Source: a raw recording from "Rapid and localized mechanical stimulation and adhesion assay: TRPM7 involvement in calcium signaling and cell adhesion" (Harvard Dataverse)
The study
The authors built a device that vibrates a soft gel locally beside a cultured cell, and filmed calcium in human umbilical vein endothelial cells (HUVECs). One series varies the gel coating; the other compares siRNA against the ion channel TRPM7 with non-targeting siRNA.

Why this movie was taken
It is one of many recordings collected to compare conditions, here the non-targeting siRNA control (given 2 days earlier), on fibronectin-coated 20 kPa polyacrylamide at 37 C. Left: DIC. Right: same field, YPet/ECFP ratio of the Cameleon FRET sensor (higher = more calcium), log colour scale: blue <=1.5, cyan 2.0, green 2.7, yellow 3.7, red >=5. Brightness follows sensor fluorescence; colour in dim areas is unreliable. 40x widefield, pixel size not recorded. 45 unevenly spaced frames, 0-976 s: about 30 s apart at baseline, about 5-10 s after each stimulus, then 30 s again. Stimuli are logged between frames 5 and 6 (120-230 s) and frames 23 and 24 (573-669 s). Imaging paused while a glass probe, set about 6 µm from the cell edge, briefly vibrated the gel (about 207 Hz) and was lifted; the vibration is not filmed and probe position is not logged. Fluorescence was smoothed and background-subtracted, with no bleach or drift correction.

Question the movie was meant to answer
Does the calcium ratio in this control cell change after each vibration, and if so when, where and for how long?

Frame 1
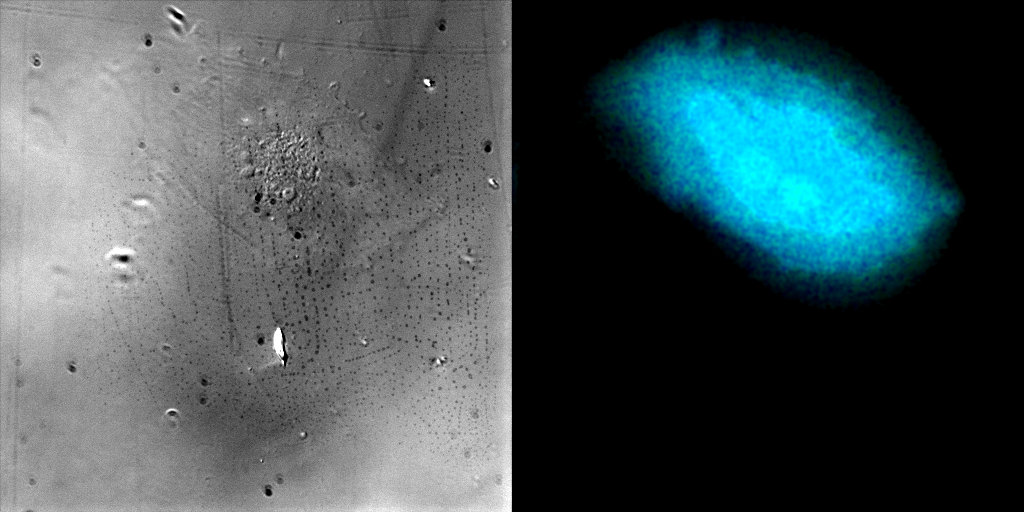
This is a single, well-spread human endothelial cell resting at low cytosolic calcium before any vibration. It grips fibronectin through integrins, which couple the soft gel to its actin cytoskeleton. Endothelial cells keep cytosolic calcium near 100 nM by pumping it out across the plasma membrane and into the ER. Force can break that balance by opening channels in the membrane or by triggering IP3-driven release from the ER, and pumps then restore it. TRPM7, a calcium- and magnesium-permeable channel implicated in mechanical responses, should still be present, because the siRNA here is non-targeting. The experiment asks whether shaking the gel beside the cell is enough to raise calcium.

For now the Cameleon ratio sits at about 1.9 and is nearly uniform across the well-lit cell body, with no hot spot or wave, as expected of an unstimulated cell, although one frame cannot exclude spontaneous oscillations. The ratio is 3-5% higher in two rounded patches within the granular, vesicle-rich region seen in DIC, probably the organelle-packed cell centre. That could be a small real difference or an effect of cell thickness and sensor distribution. The sensor signal has already fallen by about half at the cell edge seen in DIC, and the dim rim outside that edge is probably out-of-focus light, so ratios there say little about calcium.

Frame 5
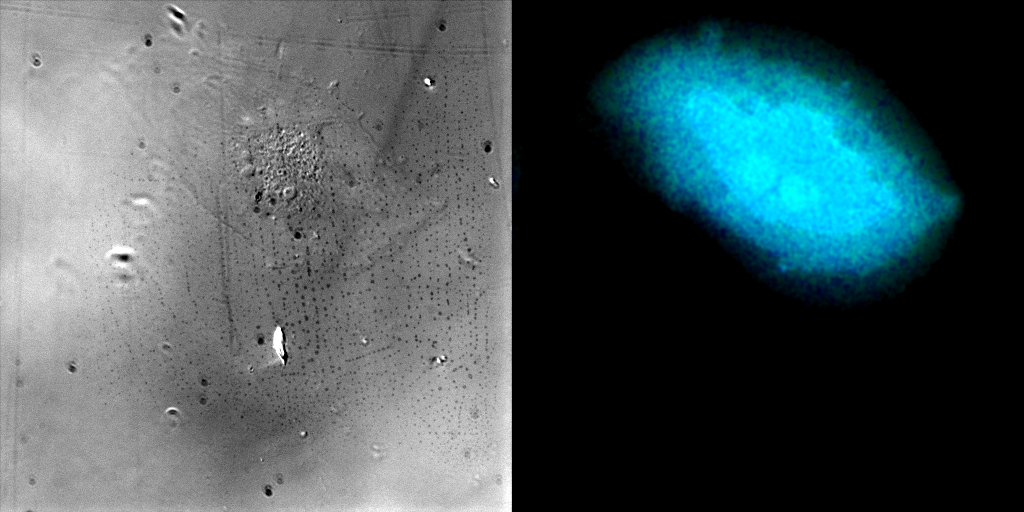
The cell holds a steady resting calcium level. Across five baseline samples, 30 s apart over 120 s, the Cameleon ratio stays at 1.92-1.93 throughout the well-lit cell body, with no rise, wave or repeated spike. Leak into the cytosol and removal by the membrane and ER pumps are therefore probably balanced. Endothelial calcium transients often last tens of seconds, so regular large oscillations are now unlikely, although a brief or very local event could fall between samples.

The slightly higher patches near the vesicle-rich centre stay in the same place, which favours a fixed feature, such as local thickness or sensor environment, over a passing calcium release. A drift of about 3% in the dim rim along the upper flank grows until 90 s and has eased by 120 s. It lies largely outside the cell edge seen in DIC, so it should not count as signalling. The cell also stays spread, with no retraction visible, so it enters the first vibration with a stable reference level.

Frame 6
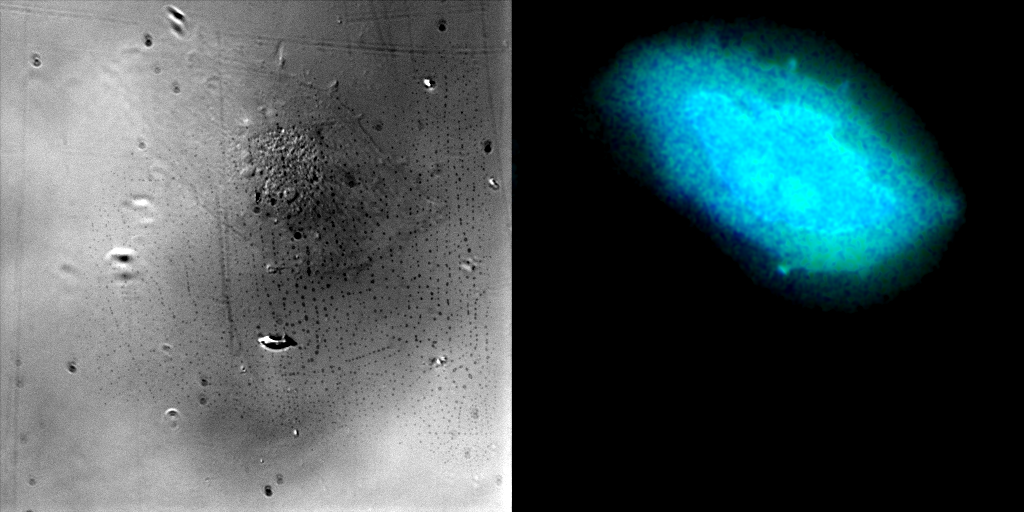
The cell's first sample after vibration, at 230 s, shows no large, cell-wide calcium rise, but one flank has probably let in or released a little calcium. Over most of the cell body the Cameleon ratio is within 1% or so of baseline. Along one flank, in a patch just inside the DIC edge, it has risen from about 1.90 to 2.02, roughly 6%, after varying by only about 1% beforehand. Brief entry through force-sensitive channels would give such a weak local rise. A sub-pixel shift between the two sensor channels might add to it, but a shift should alter opposite margins in opposite directions, and the lower-left margin is unchanged.

The raised flank is on the side of the cell near a refractile particle on the gel, roughly 50 pixels outside the edge, which turned during the pause. Something disturbed the gel or fluid on that side, perhaps the probe, whose position is not logged. Because imaging stopped for 110 s, a larger transient could also have risen and been pumped away unseen. The cell remains spread without visible retraction.

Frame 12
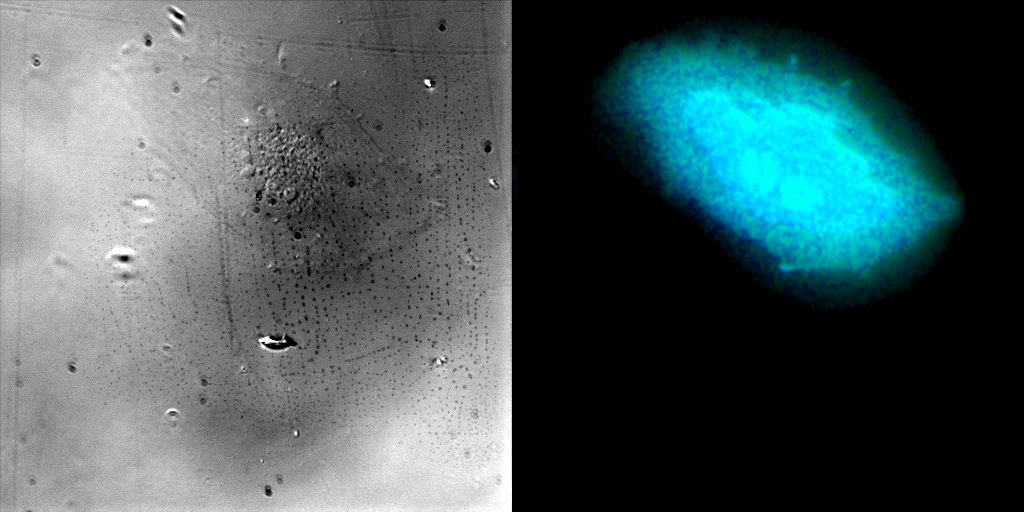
The cell keeps its calcium close to rest through the first closely sampled period after vibration, while the weak rise at one flank slowly fades. From 236 to 285 s the Cameleon ratio over the whole cell stays at 1.95-1.96, with no global wave or secondary spike, so sustained entry or repeated IP3-driven release on a large scale is unlikely here. Any larger transient that came and went during the vibration itself would still be missed.

The flank ratio falls from about 2.01 to 1.97, a little unevenly, while the cell body creeps up by 1-2% above baseline. A small local calcium load spreading and being pumped away would look like this, although so slow a decline would need some continuing leak. The group's earlier study counted changes within 10% as no response (PMC3203865), so this is at most a weak local one. It lies inside the cell edge and keeps its place from sample to sample, which makes a passing focus error less likely, but slow sensor or focus drift cannot be excluded. Two small patches in the organelle-rich centre hold their place and strength, supporting the earlier reading of a fixed feature. No retraction is visible, so vibration has provoked no obvious contraction.

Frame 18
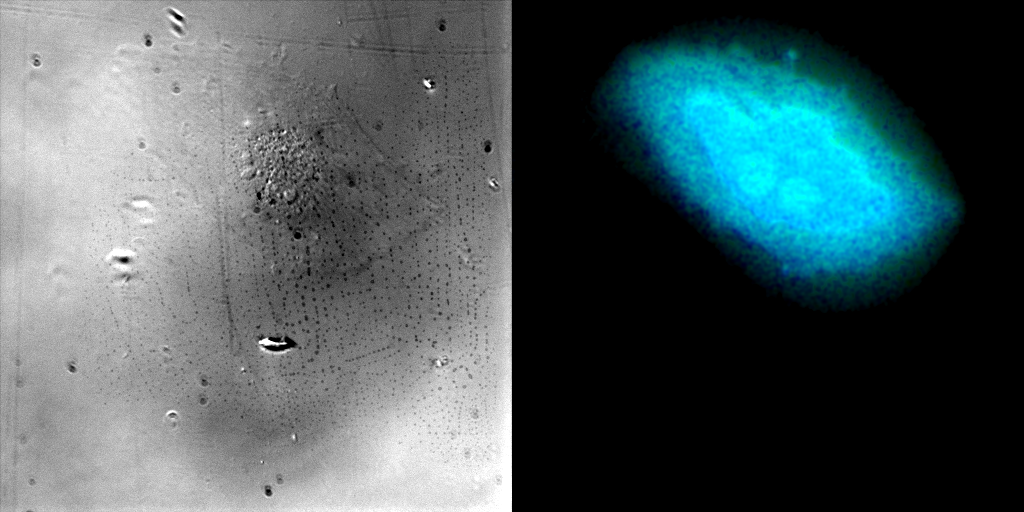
The cell returns to its resting calcium level as sampling goes back to 30 s spacing, so no delayed or oscillatory response follows the first vibration. The weak rise at the flank is still just visible at 303 s, at about 1.97, and is essentially gone by 333 s, when the ratio there is 1.91, its baseline value. The cell body reaches its own tiny maximum, about 2% above baseline, at 293-303 s and then eases to within about half a per cent of baseline by 423 s.

That order, flank first and cell body later, could mean a small local load spreading out and being pumped away. Steps this small could also come from slow changes in focus or sensor brightness, so I would call it a possible weak response, not a wave. YPet bleaching would lower the ratio steadily and would not explain a rise followed by a return to baseline.

The two central patches look like separate rounded bodies and remain about 4% above the surrounding cytoplasm, as before. Their fixed positions and shape suggest two nuclei or nuclear lobes, where sensor environment or background may differ, rather than calcium release sites, but no nuclear marker confirms this. The cell remains spread, with no visible contraction.

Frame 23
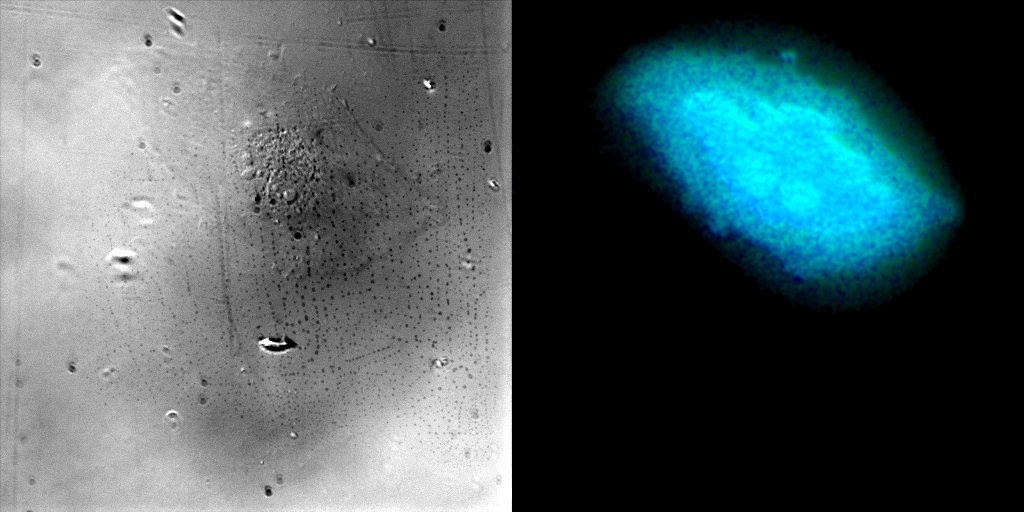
The cell ends its recovery from the first vibration at resting calcium, without a delayed wave, spike or oscillation. These samples run from 453 to 573 s, making this the last reading before the second stimulus. The Cameleon ratio stays at 1.93-1.94, its pre-vibration level to within about half a per cent, so leak and pumping are probably balanced again. The plateau also gives no sign of progressive YPet bleaching over this stretch.

In this last sample, the lower-left margin reads lower while the opposite upper-right rim reads 2-3% higher. Opposite changes at opposite edges are better explained by a focus or channel shift than by calcium entry. The flank that rose slightly after the first vibration is not part of this pairing and stays at its baseline value, so that earlier local rise had a different pattern and is not explained away by it. The two rounded central bodies hold their positions and their small offset, still consistent with nuclei or nuclear lobes. The cell shows no visible retraction.

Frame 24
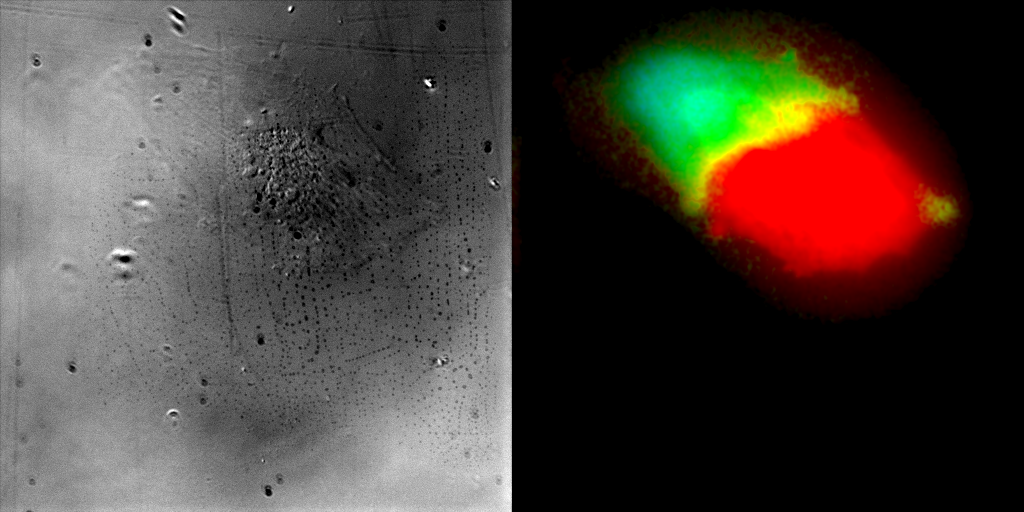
The cell now has a very large calcium rise over more than half its length, the first large response in this recording. This is the first sample after the second vibration, at 669 s. The Cameleon ratio has gone from 1.9 to 5 or more, the top of the scale, in the half that includes the flank that rose weakly after the first vibration. It falls steeply beyond the organelle-rich centre to about 2.3 at the far end, which is itself already above rest. A focus shift would not give such a large, graded change in well-lit cytoplasm.

Calcium normally evens out across a cell within seconds to tens of seconds, so a gradient this steep suggests a recent start or a continuing source. Calcium probably entered in the hot half, through force-opened channels such as TRPM7 or a membrane tear, perhaps amplified by ER release. In the group's earlier study of unmanipulated HUVECs, cell-wide responses needed both entry from outside and IP3-driven ER release (PMC3203865). One frame cannot separate these or show that the front is moving. The refractile particle that lay outside this flank has gone, so that side was disturbed again, though fluid flow could also have carried the particle off. The pointed tip of the hot end reads lower, about 4, so the signal may have begun along the flank instead of at the extreme tip. DIC striations look slightly sharper but the granules do not, and no retraction is visible.

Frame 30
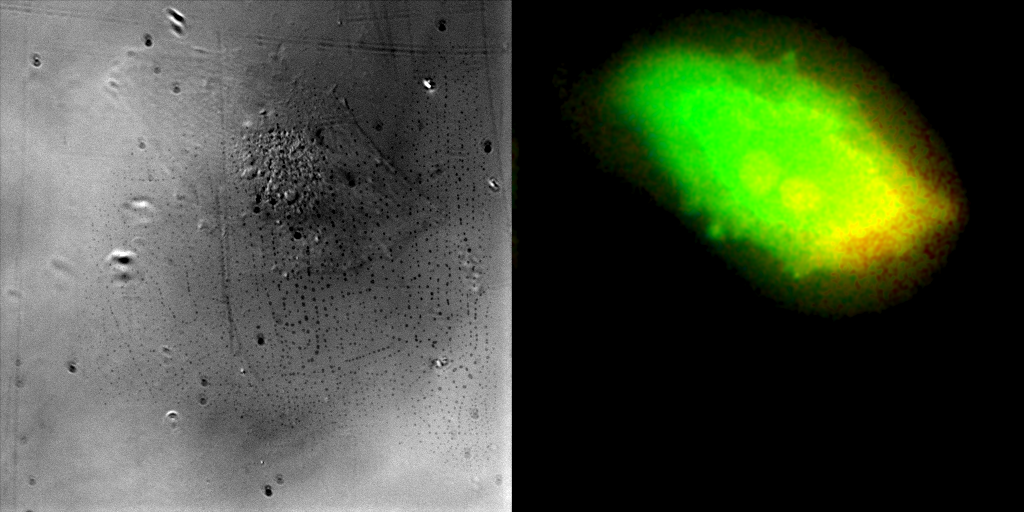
The cell spreads the calcium load towards its far end within about 10 s, then clears much of it. These six samples span only 27 s, from 674 to 701 s. In the first, the high-ratio front has advanced about 64 pixels in 5 s, well past the organelle-rich centre, confirming a moving signal. It then stops advancing: the far end peaks at about 3.2 at 680 s while the rest of the cell reaches 4-5 or more. Such weakening suggests diffusion, perhaps with ER release, losing out to pumps and buffers.

Recovery begins across the cell at nearly the same time. By 686 s the far end and the centre are both falling, and the hot end drops below the scale maximum at about 686-691 s. The hot end then falls fastest, as expected if calcium spreads out of it as well as being pumped. It still holds the most, about 3.8 at 701 s against 3.1 in the centre and 2.8 at the far end, so it took the largest load or is still leaking slightly. This argues against a large unsealed tear, though not a quickly resealed one.

The two rounded bodies stay 8-10% above surrounding cytoplasm as it falls. Their rise above rest is a steady 1.15 times or so that of the cytoplasm, with no lag, which fits a fixed difference in sensor reading better than slow clearance. Elsewhere, nuclear calcium tracks cytosolic calcium closely (PMC8467696), so nuclei remain a fair reading. No retraction is visible.

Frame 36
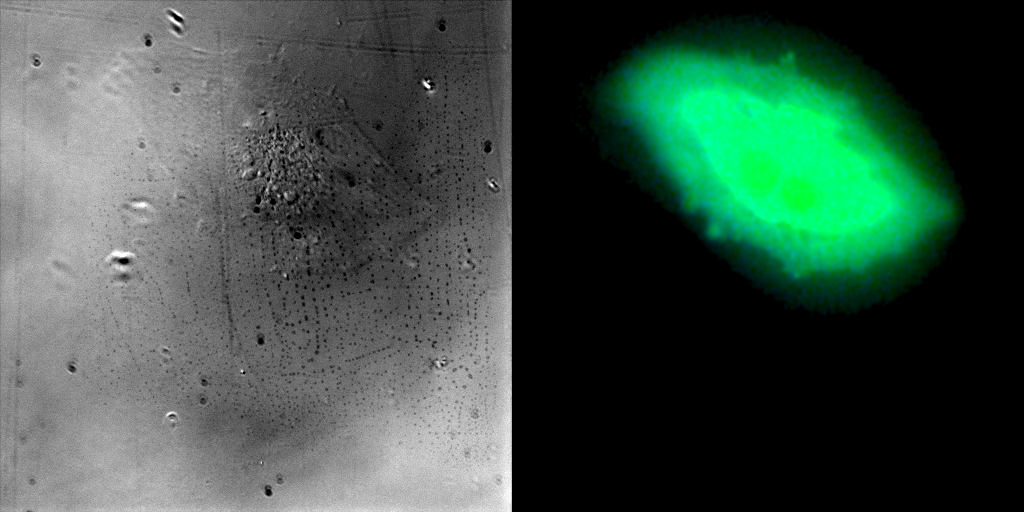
The cell clears its calcium load at the hot end as well, so recovery is now nearly uniform, though not quite complete. These six samples cover another 25 s, from 706 to 731 s. The Cameleon ratio at the hot end falls from about 3.4 to 2.4 while the far end falls from 2.7 to 2.3, so the end-to-end gradient shrinks from about 0.7 to less than 0.1. A difference of about 0.3-0.4 is still present at 716 s, and only by 722-727 s does the hot end match the centre. Loss of that gradient without a rebound argues against a lasting leak there, and favours channels that closed or a tear that resealed. Plasma-membrane and ER pumps are probably doing the clearing, with a time constant of roughly 20-35 s.

The thinner, dimmer parts of the cell read within about 2% of the bright centre, as they did at rest, so clearance is not visibly faster at the periphery. The sharp outline of the bright centre is a brightness effect and not a calcium boundary. The rounded bodies remain about 6% higher, and their excess shrinks in proportion to the cytoplasm, which again favours a fixed sensor or optical difference over slow nuclear clearance. The ratio is still well above its resting level of 1.9. No secondary wave or retraction is visible.

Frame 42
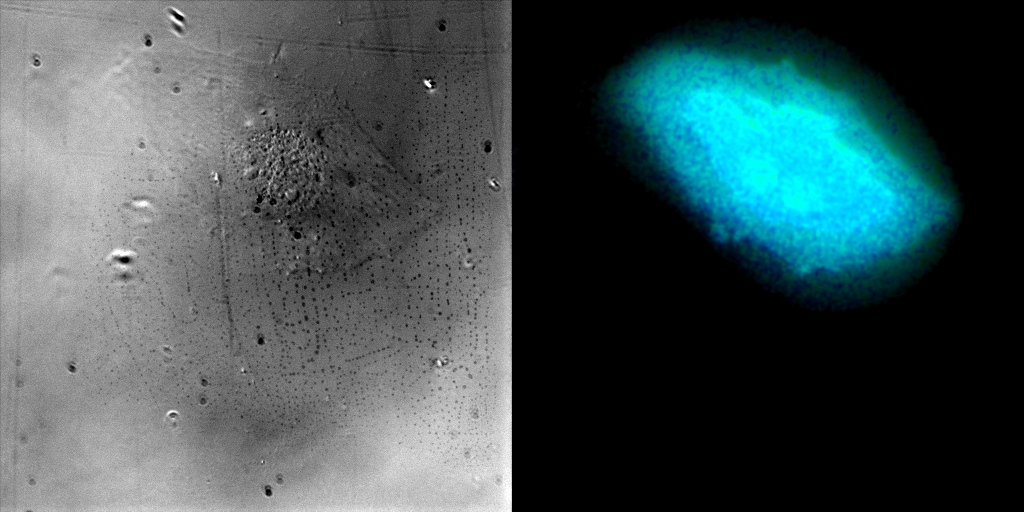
The cell finishes clearing the calcium load and settles back at rest. The Cameleon ratio falls across the whole cell body together, from 2.29 at 736 s to 2.08 at 766 s and 2.00 at 796 s, then holds at about 1.97 to 886 s. That puts it close to rest roughly two minutes after imaging resumed. The largest step, between 736 and 766 s, reflects the return to 30 s sampling and not faster pumping, because the excess is still decaying with a time constant of about 30 s.

A stable floor means removal by plasma-membrane and ER pumps again balances leak, about 2% above the level before this stimulus. This argues against an unsealed tear or prolonged store-operated entry, although a trace of either could hide in that small offset. The levelling-off also suggests that bleaching is not driving the fall.

The rounded bodies fade with the cytoplasm yet remain about 4% higher, as at baseline, so a fixed sensor or background difference is likely. A slightly higher upper-right rim and lower lower-left margin again look like a focus or channel shift. The cell shows no second wave and keeps its outline, so the transient caused no visible lasting contraction.

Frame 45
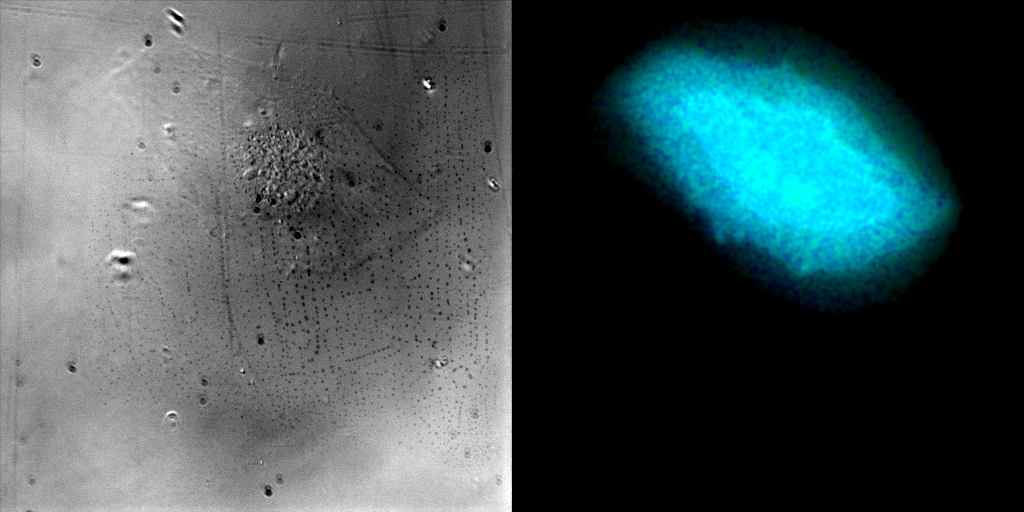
The cell stays at resting calcium to the end of the recording, about five minutes after imaging resumed. The Cameleon ratio holds at 1.95-1.96 across the well-lit body, with no new wave or spike, so pumping and leak have probably balanced again. The paired edge difference is strongest at 916 s and softens by 946 s without spreading inward, as a brief focus or channel shift would produce. The two rounded bodies keep their slight, fixed offset, and the cell shows no visible retraction.

This control cell therefore gave two very unequal responses. The first vibration left at most a weak rise of about 6% at one flank, which faded within about 100 s of the first post-stimulus sample. After the second, the cell showed one large transient, strongest in the half that includes that flank, which spread to the far end and cleared within roughly two minutes. Differences in probe placement, gel strain or brief membrane damage might explain the contrast. Full recovery fits transient channel opening, possibly with ER release, or a resealed tear; this cell alone cannot show that TRPM7 carried the calcium.

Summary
An endothelial cell on fibronectin couples gel deformation to its cytoskeleton and membrane. Cytosolic calcium reflects entry and ER release on one side, and removal by membrane and ER pumps on the other. Frame labels assume even spacing, so all times here are the logged ones.

This cell rested at a Cameleon ratio of 1.92-1.93 through its baseline (0 to 120 s). After the first vibration (imaging resumed at 230 s) most of it stayed within 2% of that, but one flank read about 6% high and faded to baseline by 333 s. When imaging resumed at 669 s after the second vibration, more than half the cell, including that flank, had reached a ratio of 5 or more, while the far end was at about 2.3. The signal then moved past the organelle-rich centre, weakening to about 3.2 at the far end by 680 s. All regions were falling within about 10 s of that, the hot end fastest. The ratio was back near 2 at 796 s, roughly two minutes after imaging resumed, and was 1.95-1.96 at the end (976 s). The cell did not visibly retract.

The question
Partly answered. After the first vibration there is at most a weak, local response: one flank reads about 6% high in frames 6-7 (230-236 s), declines through frame 14 (303 s) and is at baseline in frame 15 (333 s), while the whole cell rises by no more than about 2%. It is below the 10% threshold used in the group's earlier study (PMC3203865), and focus or channel drift may contribute. After the second, calcium clearly rises. It is already at the top of the scale over more than half the cell in frame 24 (669 s), peaks at the far end in frame 26 (680 s), loses most of its end-to-end gradient by frames 34-35 (722-727 s) and is back near baseline by frame 39 (796 s).

The onset and true peak are unresolved, because imaging paused during vibration and the scale saturates at 5. A larger, brief first response could also have been missed. Probe position is not logged. A refractile particle outside the responding flank turned during the first pause and vanished during the second, which hints that this side was disturbed, but does not locate the probe. One control cell cannot identify TRPM7 as the route.

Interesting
First, the calcium front weakened as it crossed the cell and stopped short of raising the far end fully, and the hot end then fell faster than the far end. This could mean diffusion from a local source with little regenerative ER release at the far end. Confidence is moderate, as sampling was sparse and the peak is clipped. Faster imaging with thapsigargin, IP3-receptor block or calcium-free medium would test it; a membrane-impermeant dye would reveal a tear.

Second, the same flank that rose weakly after the first vibration lay in the hot half after the second. The first stimulus may have caused entry too small to recruit ER release, and the second may have crossed that threshold. Confidence is low, because the first rise is only about 6% and the probe may have been placed differently. Repeated stimuli at one logged position with graded amplitude, imaged without a pause, would test it.

Third, two rounded central bodies kept a slightly higher ratio, 3-5% at rest and up to about 10% during recovery. Their rise stayed about 1.15 times that of the cytoplasm throughout, so they did not clear more slowly. They might be two nuclei, suggesting a binucleate cell, or other organelles. Their presence is fairly certain, their identity is not, and the offset may be optical. A nuclear stain and a nucleus-targeted calcium sensor would distinguish these.

